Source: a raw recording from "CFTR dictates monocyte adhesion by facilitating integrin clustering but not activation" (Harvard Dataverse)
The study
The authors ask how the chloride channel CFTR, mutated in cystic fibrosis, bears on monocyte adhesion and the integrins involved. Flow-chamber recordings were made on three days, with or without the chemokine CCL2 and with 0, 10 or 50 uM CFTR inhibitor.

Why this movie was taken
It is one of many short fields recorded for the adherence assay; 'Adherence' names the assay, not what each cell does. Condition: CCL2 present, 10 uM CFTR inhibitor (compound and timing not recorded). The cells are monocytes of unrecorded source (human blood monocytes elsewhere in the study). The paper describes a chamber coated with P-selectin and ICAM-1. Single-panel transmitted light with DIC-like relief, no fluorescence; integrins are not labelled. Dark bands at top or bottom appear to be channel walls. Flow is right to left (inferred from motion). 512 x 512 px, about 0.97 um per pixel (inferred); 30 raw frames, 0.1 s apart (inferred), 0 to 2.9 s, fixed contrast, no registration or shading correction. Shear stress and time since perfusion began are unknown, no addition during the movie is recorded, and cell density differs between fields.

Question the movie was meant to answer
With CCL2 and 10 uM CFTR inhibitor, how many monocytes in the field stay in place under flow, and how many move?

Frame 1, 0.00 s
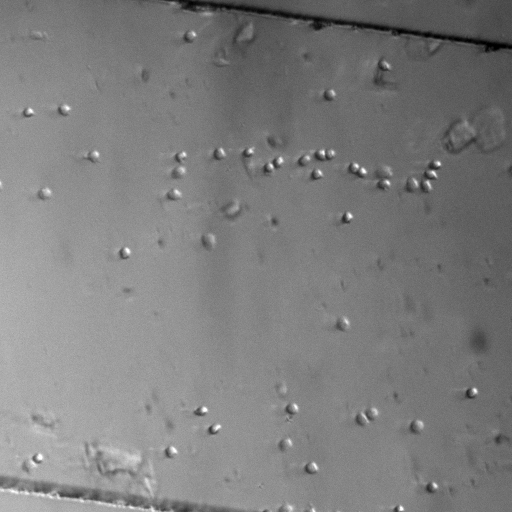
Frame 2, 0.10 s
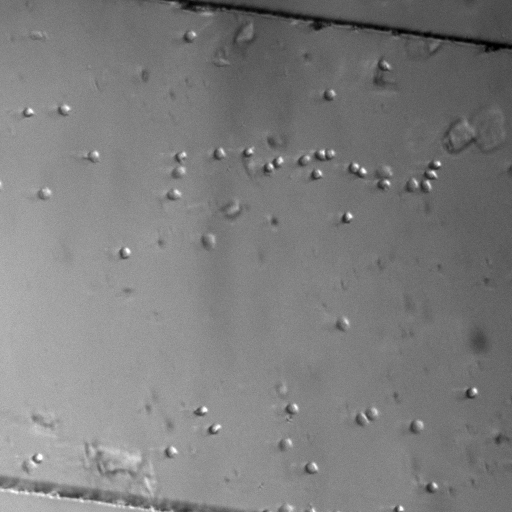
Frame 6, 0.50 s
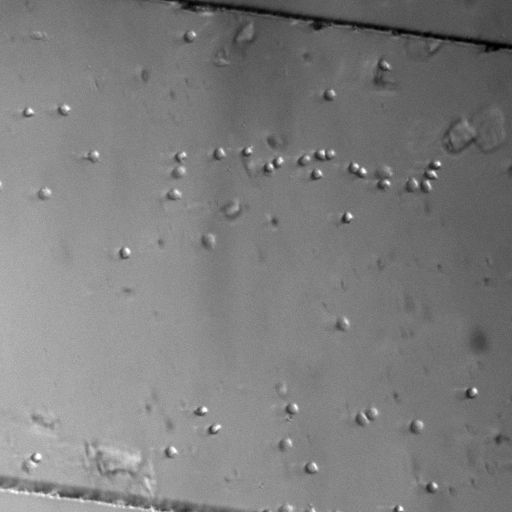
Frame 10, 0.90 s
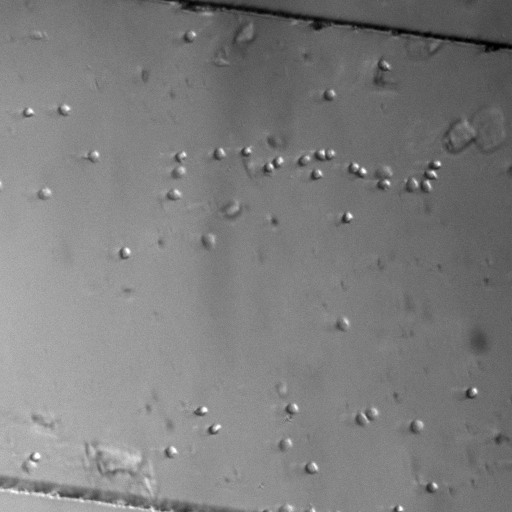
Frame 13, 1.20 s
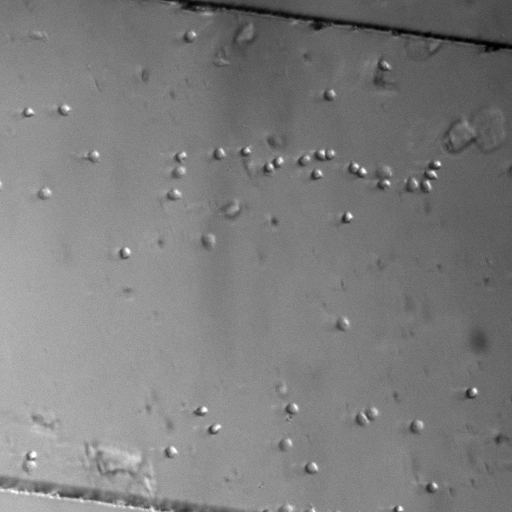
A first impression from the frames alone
Two of the three yielding monocytes lie very close to the lower side wall, where shear is usually weakest. Seen: the wall cell sits roughly 20-25 um from the wall. Extending the tilted wall line puts the edge-cut cell about as close or closer. Only a few cells lie this near the wall, including the paler neighbour that holds, yet two of them move, against one mover among about 40 cells elsewhere. Established: in a rectangular channel, shear falls toward the side-wall corner, and selectin bonds can show catch behaviour and shear thresholds. Inference: weak loading, thin coating or different contact history near the wall could favour slipping over arrest. This runs against the simple idea that the strongest drag removes cells. The numbers are very small, and one mover is at the image edge.

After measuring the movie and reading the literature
Slipping monocytes near channel wall: unsettled, cause untested
Two of the three white blood cells that creep with the flow in this clip lie about 24 micrometres from the side wall; one of five other clips, the only other one in which most cells are stuck, shows a similar excess, but the four clips with more rolling cells do not, and weak flow near the wall was never measured as the cause.

What this cannot show comes first. The idea that weak shear beside the wall favours slipping needs near-wall flow speed, a coating map and the channel height. None exists here, so the cause is untested.

The motion is real. The stage does not drift. The wall cell travels 19.5 px with the flow in 2.9 s, a mid-field cell 9.0 px, and a cell cut by the lower image edge 2.75 px. Two of these three lie about 24 px from the lower wall line, though one position is extrapolated outside the frame. More cells hold near the walls than the first reader counted: movers are 2 of 5 at the lower wall and 2 of 7 at both walls, against 1 of about 35-40 elsewhere. With three movers and a comparison chosen afterwards, p of 0.03-0.07 is weak. The leading mover also starts against a pale neighbour and rides around it.

The other movies disagree among themselves. Pooled over five fields and 1,038 tracked objects, mostly cells, wall position makes no difference to whether a cell moves: 45 near-wall movers against 44.3 expected at 25 px, 92 against 90.2 at 40 px. But four of these fields contain many rolling cells (59-94% moving). The one other mostly arrested field, field 8, does show the pattern: 5 of 11 within 25 px against 18 of 208 elsewhere (p=0.0025), still present after stratifying by position along the flow (p=0.005). By eye its upper-wall movers are genuine cells, and three more in a clump had been missed. At 40 px the same field gives 5 of 24 against 18 of 195, p=0.15. Field 8 is one of five fields examined at three cut-offs, its movers come in groups, and they also gather downstream, so these p values are optimistic.

Two further results cut against a low-shear mechanism. Near-wall cells less often travel more than 3 px in the pooled set (OR 0.54, p=0.004), as plain weaker drag predicts; without NA field 9 this is no longer significant, and field 8 alone points the other way. And if the channel is only 25 um high, floor shear at 22 um is still 95% of mid-channel; for 100 um it is 58%.

The frames are raw and unaveraged, so projection did not create the motion; but the 2.9 s excerpt and the cropped lower edge limit which cells can be counted.

Side-wall slow rolling is reported in other microchannels (PMC6008471). The source paper could not be opened. Patchy weak holding plus chance remains likeliest; a near-wall excess limited to arrested fields is open and worth counting over all fields.

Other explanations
(a) A real near-wall excess of slipping confined to mostly arrested fields, cause open (thin coating, later arrival, lower shear): about 35%. For: main field and field 8. Against: two fields of one condition; field 8 is one of five tested at three cut-offs; at 40 px it is 5/24 vs 18/195, p=0.15; fields 5 and 1 of the same condition do not show it.
(b) The reader's mechanism, low shear with catch bonds or a shear threshold: about 7%, a subset of (a). Needed tests (near-wall bead velocity, coating map, channel height) cannot be run here. Against: pooled near-wall cells less often travel >3 px (OR 0.54, p=0.004; but OR 0.66, p=0.15 without NA field 9, and field 8 alone goes the other way, OR 2.64, p=0.33), which fits plain weaker drag. Computed floor shear at 22 um is 0.95 of mid-channel for 25 um height, 0.79 for 50, 0.58 for 100.
(c) Contact with the pale neighbour moves the wall cell: possible contributor for that one cell, about 40%; it keeps moving after parting and this cannot explain the edge-cut cell.
(d) Band is not a wall: about 3%; two parallel bands about 480 px apart.
(e) Drift or tracking artefact: excluded for the three movers.

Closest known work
PMC6008471 (opened, passages), the nearest: in ICAM-1/CXCL12 microchannels with red cells, leukocyte adhesion and ICAM-1-mediated slow rolling gather at the side walls, and shear is highest at the centre. Same: movement of held cells linked to the side wall. Differs: red cells, expansions, cells on the vertical wall itself, no P-selectin. Left as new, if real: slipping of otherwise arrested monocytes on the floor within 25 um of the wall.
PMC2740820 (opened, passages): leukocyte margination to side walls; not slipping of adherent cells.
PMC7013535 (opened, passages): model of catch-bond rolling with lower and upper critical shear rates; no side walls.
PMC5663538 (opened; searched words gave no match): selectin rolling persistence.
Coghill 2013 on channel geometry appears only in a reference list; not opened.

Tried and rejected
My first conclusion, 'no repeat in 0 of 5, not real', is withdrawn: it rested on the 40 px pooled test and hid field 8. An earlier quoted 'p>0.68' for the 1 px tests was wrong; the lowest was 0.60.
Power: 95% for a threefold effect pooled, but only 49% in field 8 alone, and a pooled test assumes the same effect in rolling and arrested fields.
First detector kept debris; the matched template keeps a little and misses cells near the image top. The automatic main-field row contains a template jump and debris, so that field was counted by hand. Dropping low-contrast objects keeps the 40 px pooled null (p=0.26 and 1.0).
A looser detector picks up much static wall texture. Its rates are unusable for rolling fields (ORs far below 1 are an artefact); in the main field it gave 1/22 vs 1/51 (p=0.51), as it misses the edge-cut cell. In field 8 it gave 10/29 vs 15/210, p=0.0001, despite the added static texture, though some tracks on the band are unverified.
Mover size: no difference in field 8 (p=0.52).
Not testable: near-wall velocity, coating, channel height, arrival time.

